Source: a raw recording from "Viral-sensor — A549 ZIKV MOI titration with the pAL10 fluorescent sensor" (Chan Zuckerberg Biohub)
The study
Live A549 human lung adenocarcinoma cells carrying the fluorescent Zika-virus sensor pAL10 were filmed on a Dragonfly confocal, in one uninfected well and in wells given Zika virus at MOI 0.2, 1 or 5 (16 fields each), as part of a viral-sensor timelapse effort. From general knowledge, not the record: such sensors are anchored in the endoplasmic reticulum and move into the nucleus once the viral protease cuts them.

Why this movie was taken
It is one field of the uninfected control well (03), for comparison with the infected wells. Left: sensor fluorescence (GFP channel, white). Right: label-free phase of the same field, one plane. 100 frames, 30 min apart, 0 to 49.5 h after the first frame; 0.412 µm per pixel. No virus was added; time since infection is not recorded. Fluorescence is a projection that may not span the whole cell depth, shown at fixed contrast with gamma 0.7; the brightest parts can saturate. Bleaching, drift and focus are uncorrected. Fields of one well may overlap, so they are not independent replicates. The field was not chosen for what it shows.

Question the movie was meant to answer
Without virus, where is the sensor signal within the cells, and do its distribution or brightness, or the cells' number, shape and position, change over about two days?

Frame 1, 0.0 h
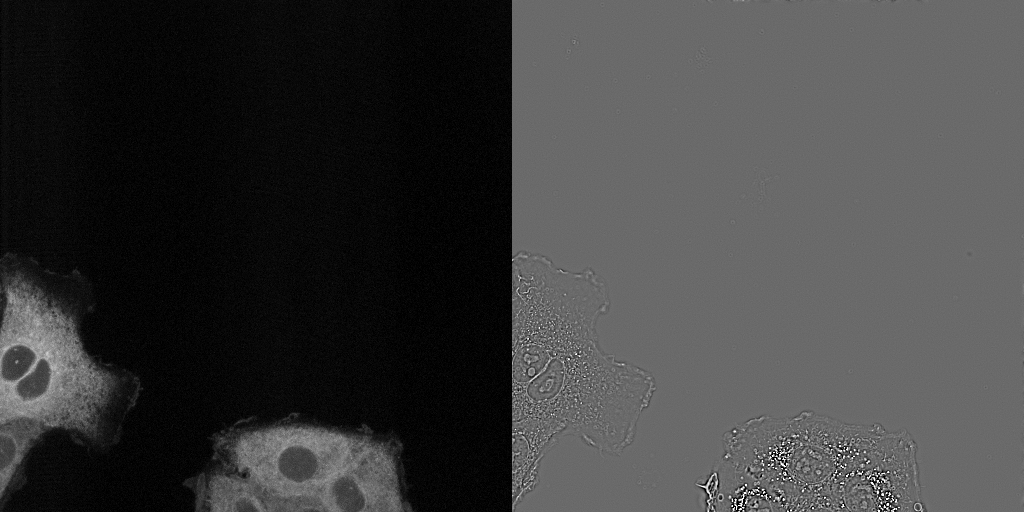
These A549 lung carcinoma cells carry pAL10, a sensor that, in designs of this type, is tethered to the endoplasmic reticulum and freed to enter the nucleus only when the Zika protease NS2B-NS3 cuts it. No virus was added here, so the field tests whether the sensor stays put over two days while the cells migrate, grow and divide.

At the start, the sensor reads as uncut: it fills the cytoplasm and leaves every visible nucleus darker. Its fine mesh, densest around the nuclei, fits an ER pool, though this resolution cannot rule out some soluble protein. The signal fades toward the cell margins, where phase shows broad, thin, ruffle-edged lamellae, probably because little ER reaches these actin-rich sheets. One small bright spot lies over a nucleus in the left group; it could be an ER-filled fold of the nuclear envelope.

Two closely apposed nuclei in that group appear to share one cytoplasm, suggesting a binucleate cell, perhaps from failed cytokinesis. The lower island packs refractile granules around its nuclei, probably lipid droplets or lamellar body-like vesicles, which A549 cells often hold. Both groups are spread and attached, facing a large cell-free area into which they could migrate.

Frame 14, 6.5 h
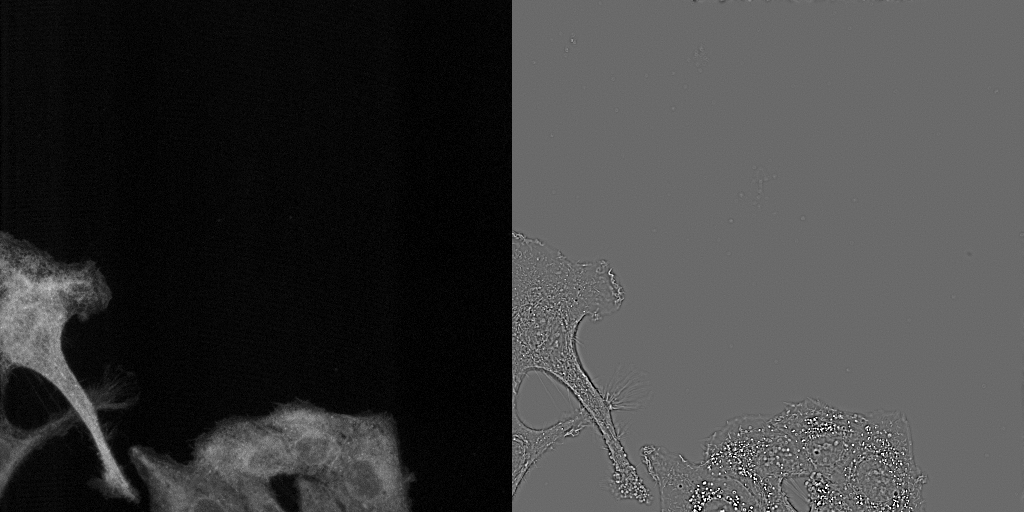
The left binucleate cell is repolarising. It lost its broad lamellae and drew out a spike that snapped back by 4 h, leaving retraction fibres, as the body stretched toward the island. By 6.5 h it has a ruffling front on the far side and a thin tail near the island, probably actin-driven protrusion with slower adhesion release at the rear. Its paired nuclei stay together, supporting one shared cytoplasm, while the lower neighbour pulls away and opens a gap.

In the island, the central cell divided: at 2 h it had rounded inward on radial fibres around a ragged sensor-free mass, probably condensed chromosomes; by 3 h two compact cells lay side by side in its place, respreading by 4.5 h. A cell at the field's lower edge then rounded on fibres at 5.5 h, opening a gap beneath them; it may also be mitotic, but lies mostly out of view.

The sensor extends into the protrusions and tail, as cytoplasm and ER would. Nuclei contrast less but never become brighter than the cytoplasm. Thicker cells or a focus shift, projecting ER over nuclei, explains this better than sensor cleavage.

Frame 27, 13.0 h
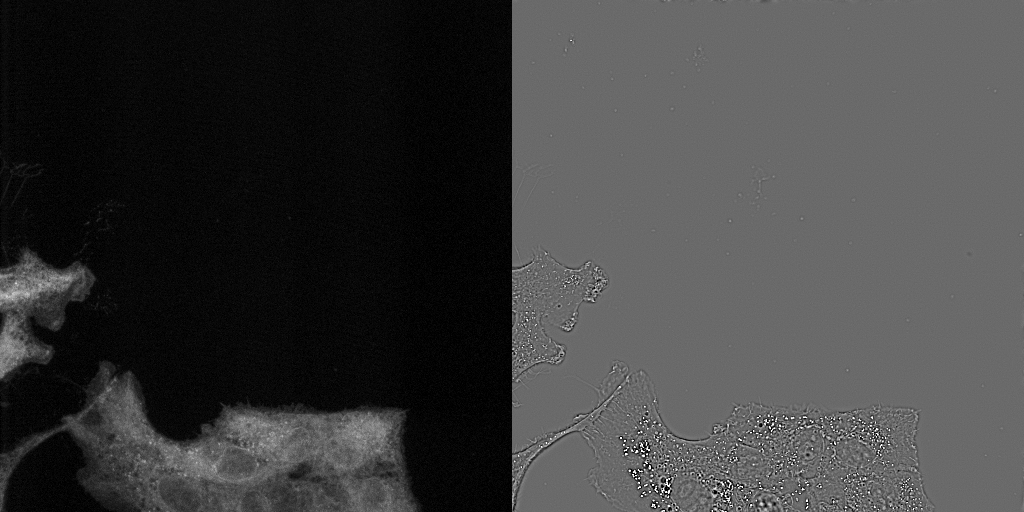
The left binucleate cell fails to hold its new polarity. Its tail let go of the substrate near the island by 7 h and retracted, leaving long fibres. The cell then narrowed, and by 10 h had withdrawn almost out of view. Fluorescent threads and beads, migrasome-like, still mark its former edge at 13 h. Some sensor may therefore be soluble or in other membranes, although migrasomes can also carry out ER proteins [PMC12365025]. Ruffling lobes enter from 10 h, but whether they belong to the same cell is uncertain.

In the island, another cell divided. Its nuclear outline faded in phase at 7.5 h, it rounded up on a fan of retraction fibres at 8 h, and by 8.5 h two cells faced each other across a fresh slit, both with nuclei by 9 h. Their respreading had nearly closed the slit by 11 h. The island also advances leftward: an edge cell reached the lower neighbour's thin process by 10 h, then spread along it, perhaps using it as a support.

Island nuclei are again clearly darker, one with a bright rim fitting ER-continuous nuclear envelope, which supports uncut sensor.

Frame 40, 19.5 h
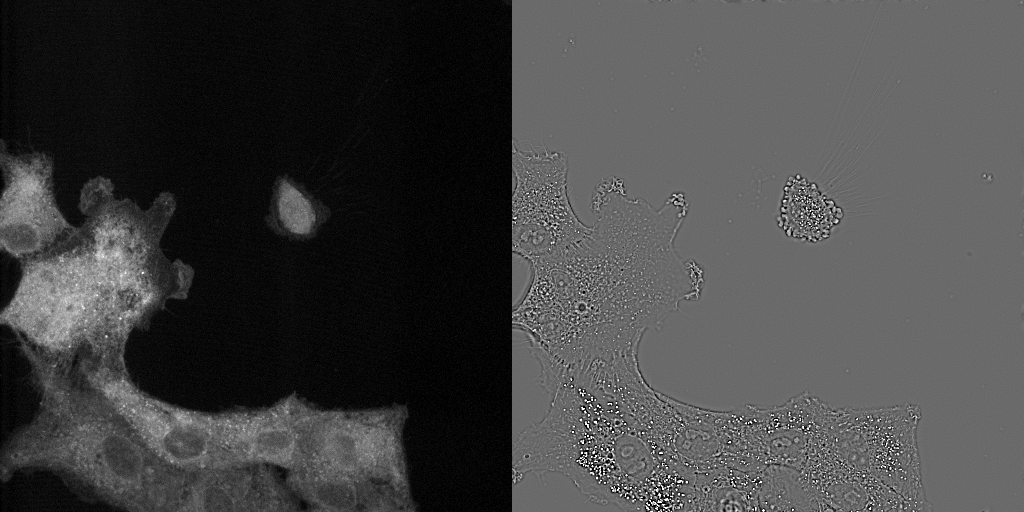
Cells are now crossing the open space, and one has bridged it. The first left-hand cell touched the island with a tail from 13.5 h, but this thinned and let go by 16 h. Its side lobe collapsed to a fibre-trailing sliver by 17.5 h. Below it, a larger, puncta-rich cell put in a ruffle by 16 h, met the island at about 17 h, and within two more hours had spread a broad ruffling sheet joined to it. The island's free edge became a smooth concave arc between the new contact and its far cells, suggesting contractile tension.

A lone cell entered from above by 16 h, crawling behind a ruffled front. At 18.5 h it still had a long tail; by 19.5 h it was compact and ringed with bleb-like bulges, leaving retraction fibres. Tail release, early mitosis or the start of death could explain this. Its bright oval centre is roughly nucleus-sized, but may be thickened cell body, so it is not evidence of cleavage. Island nuclei remain dark and rimmed, supporting uncut sensor.

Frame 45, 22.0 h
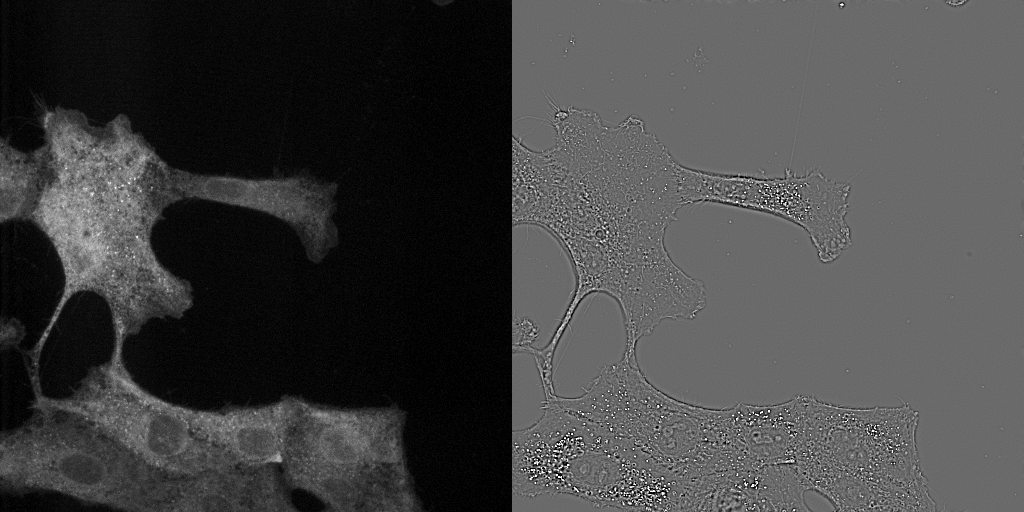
The lone cell was neither dying nor dividing: it respread without splitting, so its rounding was probably tail release and recoil. By 20 h it had put out a ruffled front toward the large puncta-rich cell, and by 21–21.5 h it had touched it. The ruffle at that end then disappeared and a new one grew at the opposite end, fitting contact inhibition of locomotion, although a thin attachment remains. Its bright centre dispersed as it flattened, and by 22 h a darker nucleus with a faint rim is visible, supporting thickness rather than sensor cleavage.

The large cell meanwhile pulls away from the island. Its broad contact tore into fibres at 20 h, then narrowed to two sensor-filled tethers around concave gaps, as expected if contractile tension outpaces adhesion release. It now overlaps or joins its upper-left neighbour. Two faint nuclear outlines suggest it may be the returning binucleate cell. A persistent sensor-free hole matches a ring in phase, probably a vacuole.

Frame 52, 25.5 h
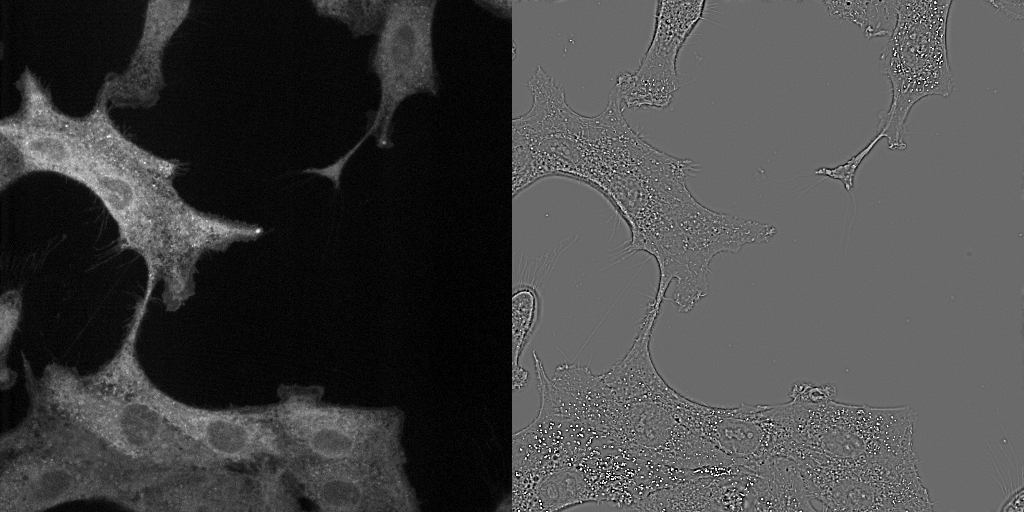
The lone cell completes its escape from the large cell: its attachment thinned to a thread by 23 h and had parted by 23.5 h, as its ruffled front turned away. This supports contact inhibition of locomotion. Its rear then failed to release, and a forked tail stayed anchored and stretched as the body crawled on, probably held by long-lived adhesions.

The large cell also lost one island tether by 23.5 h, leaving retraction fibres, while the other lengthened. It spread a broad ruffled lobe away from the island, but within half an hour this narrowed to a bright-tipped spike beside a smaller lower lobe, so its protrusions compete without one stable front. A newcomer from above now touches its upper projection.

Two rimmed, darker nuclei now stand clearly apart in it, with no visible border between them, so a binucleate cell is likely. One holds a small bright speck at 24.5 h, as one of the paired nuclei did at 0 h, which favours its being the returning binucleate cell, though their wider separation and the loss from view between leave this unproven. Island and lone-cell nuclei stay darker too, so stretching and detachment produce no visible nuclear sensor accumulation.

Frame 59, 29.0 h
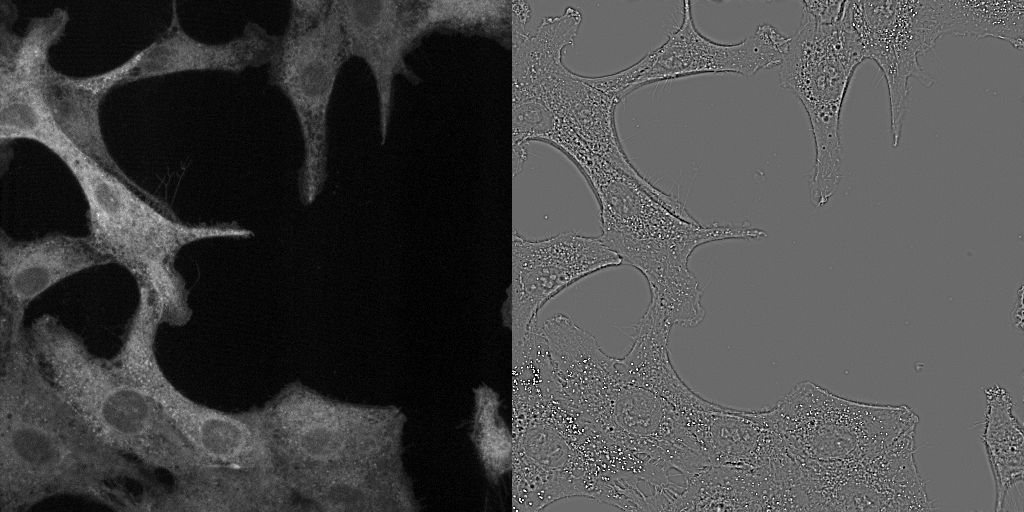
The scattered cells are linking into an open network. At 26 h the lone cell's stretched tail let go and was drawn in within half an hour. A vacuolated neighbour then spread beside it and sent a tongue into the open space.

The large cell's island link is renewed rather than simply lost. Its lower lobe overlapped the island's projection by 26 h, thinned to a fibre-lined tether at 28 h, then broadened again as ruffles returned, suggesting cycles of protrusion and contraction. Its upper spike withdrew by 29 h, leaving branched fibres. A compact cell from the left spread between 27 and 28 h and joined its underside.

The cell from above does not turn away on contact. It slides along, perhaps beneath, the large cell, so contact inhibition is not uniform here. By 29 h an arm above it reaches the vacuolated cell, but whether that arm belongs to the same cell is unclear.

Clearly visible nuclei stay darker than cytoplasm, including in the freshly spread cell, consistent with uncut sensor.

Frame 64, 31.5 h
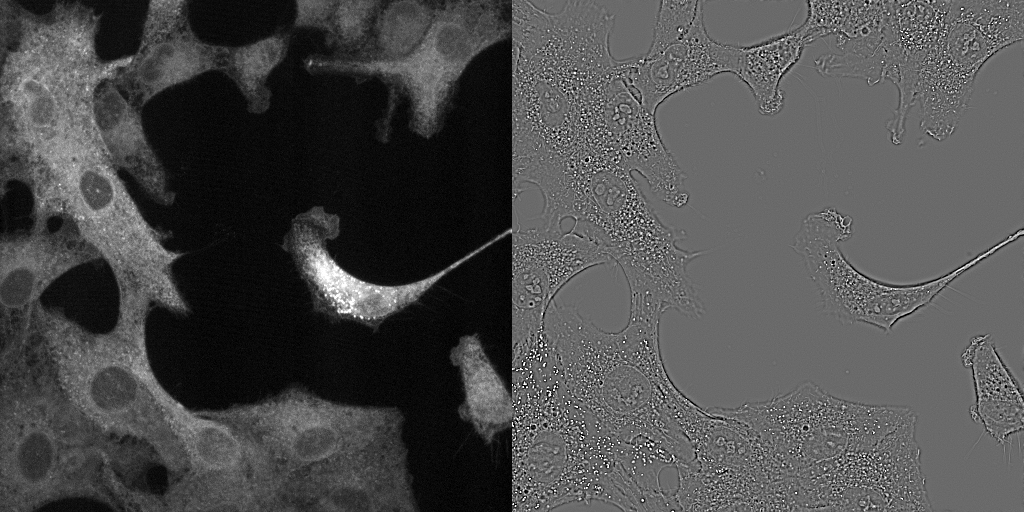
The open space gains a fast migrant. A strongly fluorescent cell entered behind a ruffled front by 29.5 h. Its front narrowed at 30 h, re-ruffled by 30.5 h and turned sharply by 31.5 h, bending the body, while the rear stretched to a thin tail. This suggests the front is re-steered while rear adhesions hold. Bright puncta crowd its cytoplasm, perhaps vesicles or sensor aggregates, yet its nucleus is darker than the cytoplasm around it. High expression or thickness therefore explains its brightness better than cleavage.

The vacuolated cell probably divided. Its nuclear outline faded at 29.5 h, it pulled in its tongue and was a sphere on radial retraction fibres at 30 h, and by 31 h two granular cells joined by a narrow neck lay there. The lower one began to ruffle by 31.5 h.

The process along the large cell peeled away from 29.5 h, became a club-ended tail and was withdrawn by 31.5 h as its owner ruffled sideways. It was thus a separate cell's tail, resting on the large cell's flank without permanent attachment. The large cell's spike shortened to a toothed edge, while its island bridge held. Its nucleus remains sharply dark, with the small bright internal speck, possibly an envelope fold.

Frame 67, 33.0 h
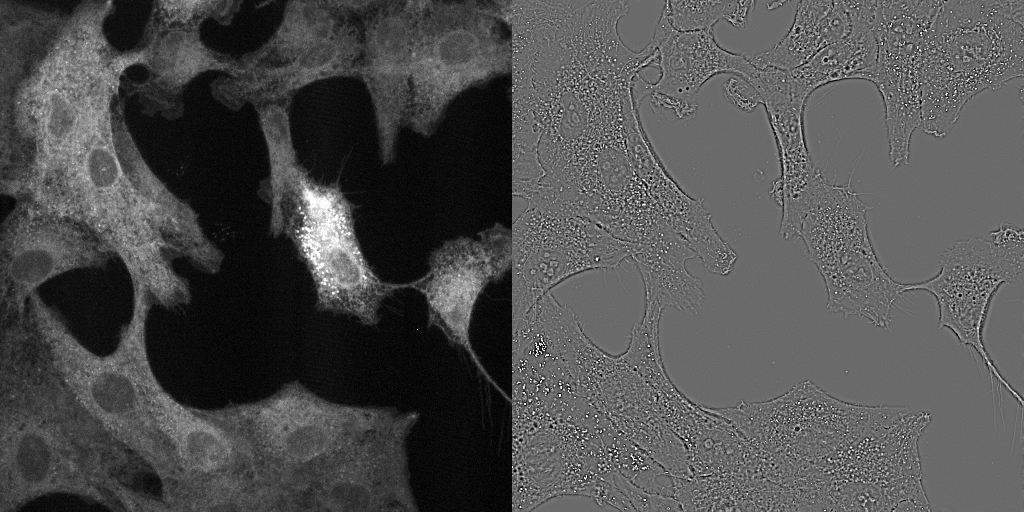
The fast migrant stalls as neighbours reach it at both ends. Its stretched tail let go by 32 h, leaving fibres where it had been anchored, and its ruffled front collapsed. A second cell, ruffling in from the lower edge, touched its rear at the same time. By 32.5 h that cell had grown a new ruffle pointing away, and by 33 h their contact was a thin strand, again fitting contact inhibition of locomotion. Meanwhile the lower of the probable daughters above spread as a tongue across the gap, with its nucleus visible in it by 32.5 h, when it touched the migrant's other end, and overlapped it by 33 h. The migrant now has spiky margins and no dominant front.

As these cells spread, their thin margins show a lacy sensor mesh, stronger support for an ER pool than the thick cell bodies gave. The migrant's nucleus is rimmed and darker than its crowded cytoplasm, so high expression still brings no nuclear accumulation.

The flank cell again extends a ruffled lobe along the large cell, whose island bridge has narrowed but held.

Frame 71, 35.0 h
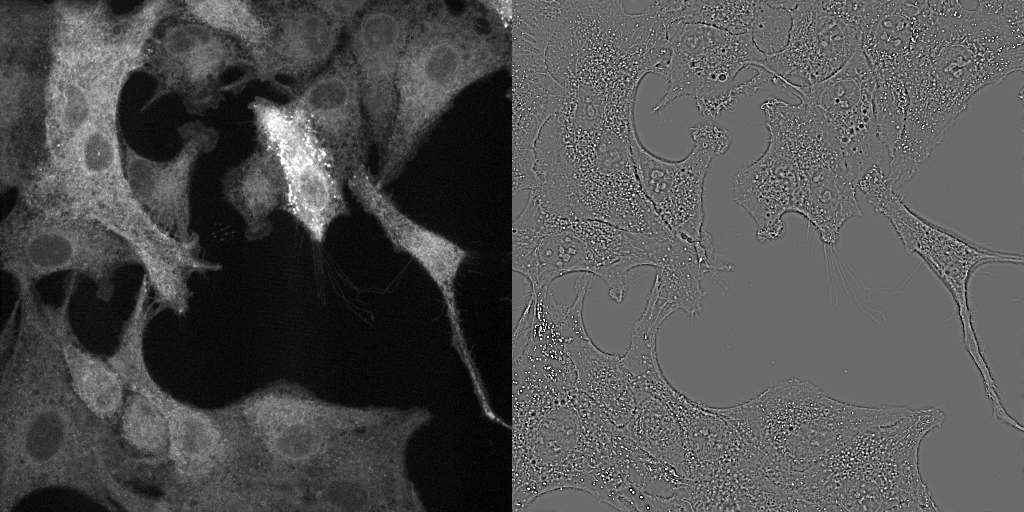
An island cell has divided, with chromosome separation showing more clearly than in earlier divisions. The cell bordering the large cell's bridge lost its dark nuclear outline and drew in its edges by 33.5 h, was compact with dark bands across it at 34 h, probably separating chromosomes excluding the sensor, and became two compact cells by 34.5 h. By 35 h each has a nucleus, only weakly darker than its cytoplasm; compact shape or soluble sensor trapped as the envelope reformed could explain this without cleavage.

The fast migrant restarts, reversing toward the upper cells. Its lower end thinned into a tail, then recoiled after 34.5 h, leaving branched retraction fibres. The dim probable daughter touching it moved its nucleus down by 33.5 h and settled alongside, while a vacuolated cell spread up to both.

The lower neighbour turned back, extending a ruffled arm to this cluster by 35 h, so its earlier repulsion was brief. The migrant's nucleus stays rimmed and darker.

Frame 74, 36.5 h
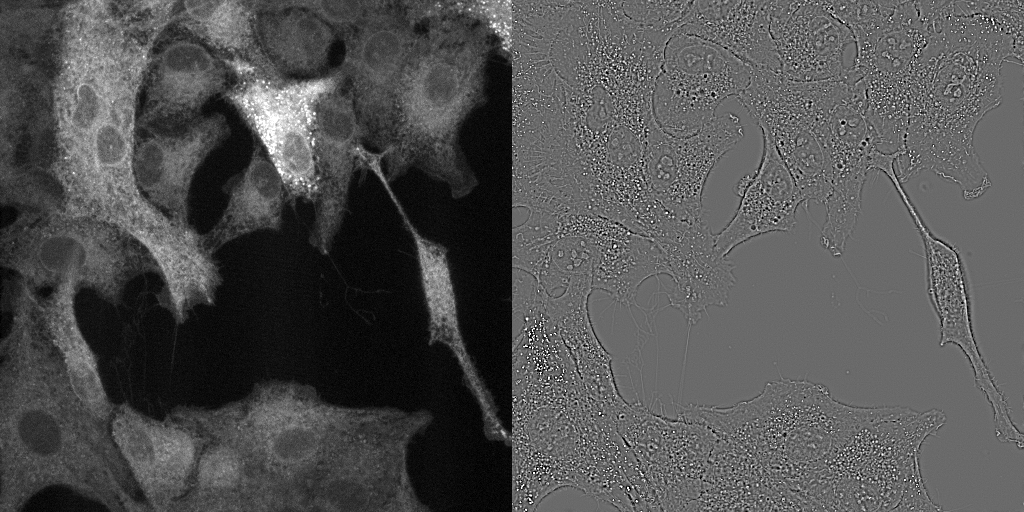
The network rewires: the island loses its bridge to the large cell while the migrant cluster gains one. The island bridge thinned to a bright strand at 35.5 h, a fibre-fanned thread at 36 h and mere retraction fibres by 36.5 h. At the bridge's base an island cell, next to the recent daughters, lost its nuclear outline at 35.5 h, rounded by 36 h and lay as two adjoining bright bodies at 36.5 h, so it is probably dividing; its rounding probably helped pull the bridge off. One daughter of the 34 h division stretched up along the gap as an elongated cell. The other now shows a darker nucleus, as expected if post-mitotic weak contrast was temporary.

The dim cell beside the fast migrant extended an arm to the large cell by 36 h, and its nucleus came clear of the migrant. The migrant itself widened against the upper cells. Another dim neighbour protruded downward to the migrant's abandoned fibres, perhaps using them as a track.

The lower neighbour lost its side arm and moved off, its cluster contact stretched into a thin tail. The migrant's nucleus, briefly low in contrast at 35.5 h, is again darker and rimmed, consistent with changing thickness and uncut sensor.

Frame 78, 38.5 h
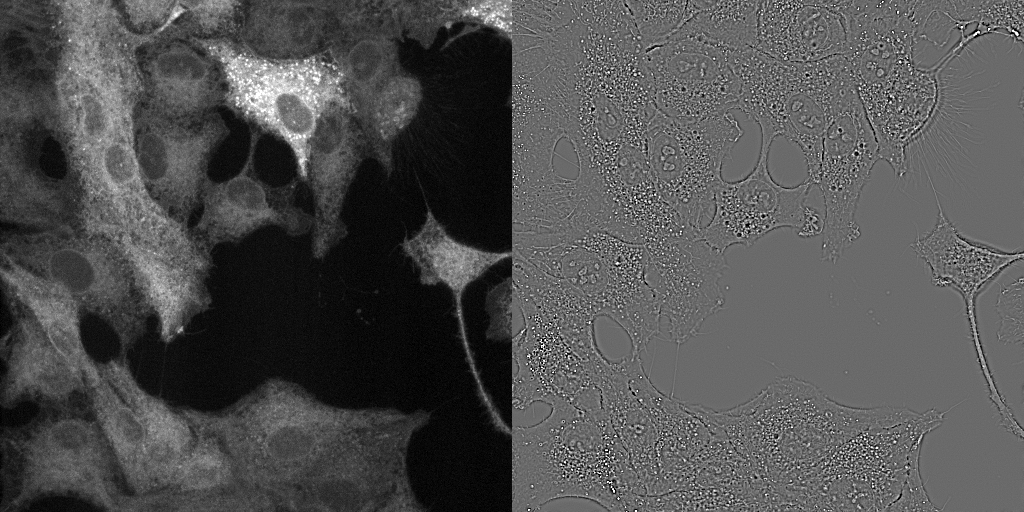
Mitosis dominates this interval. In the island, the leftmost cell divided: its large dark nucleus, intact at 36.5 h, gave way to a ragged sensor-free mass at 37 h, probably condensing chromosomes. By 37.5 h the cell had drawn in on radial fibres, and at 38 h two cells were respreading over its place. By 38.5 h each again has a darker nucleus, and only a small hole remains toward the large cell's underside.

The well-spread cell right of the migrant cluster is probably entering mitosis too. Its nucleoli faded in phase by 38 h as its edge hollowed into concave arcs and spikes, and within half an hour it rounded to a compact body on a fan of retraction fibres, its dark nucleus no longer outlined.

The lower neighbour repolarises rather than simply leaving. A ruffle budded beside its stretched tail at 37 h and it became three-armed by 37.5 h, while the tail thinned to a fibre and a new lobe spread on the opposite side.

The migrant's lower end narrows to a spike, and its nucleus is now distinctly dark and rimmed, again consistent with uncut sensor.

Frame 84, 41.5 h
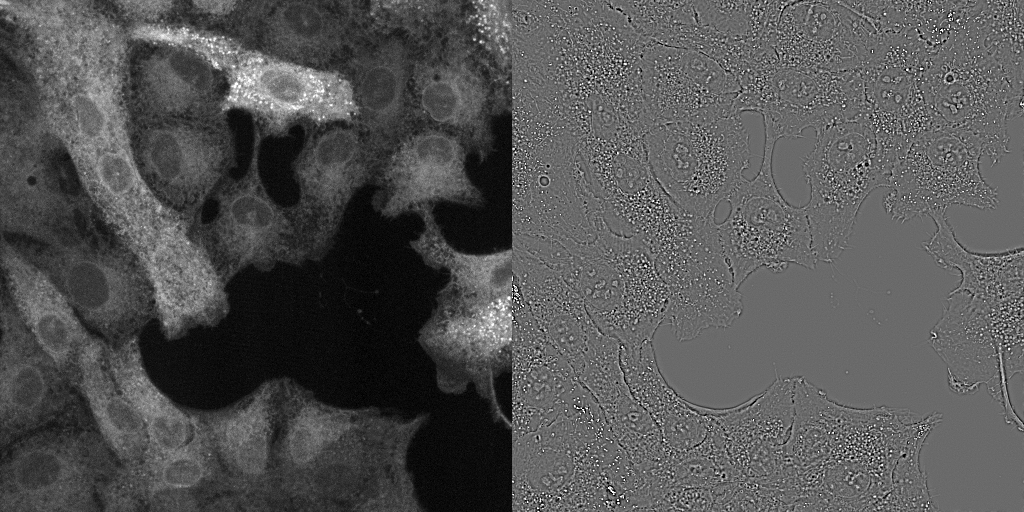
Two divisions complete here. The rounded cell beside the migrant cluster became two compact cells by 39 h. They respread, and by 41 h both had rimmed, darker nuclei. In the island, a cell with a clear nucleus at 39.5 h held a ragged sensor-free mass at 40 h, probably condensed chromosomes excluding ER. It dimmed at 40.5 h, perhaps rounding above the imaged depth, and became two cells separated by a gap at 41 h, almost closed by 41.5 h. Their centres are not yet clearly darker; thickness or sensor trapped as nuclei reformed could explain this, as after the 34 h division.

The three-armed cell ruffled toward the lower new daughter, touched it by 40.5 h and kept the bridge as it stretched, while a puncta-rich newcomer spread against its other side. The migrant withdrew its lower spike and elongated.

The large cell keeps both nuclei within one continuous strip, strengthening the binucleate reading.

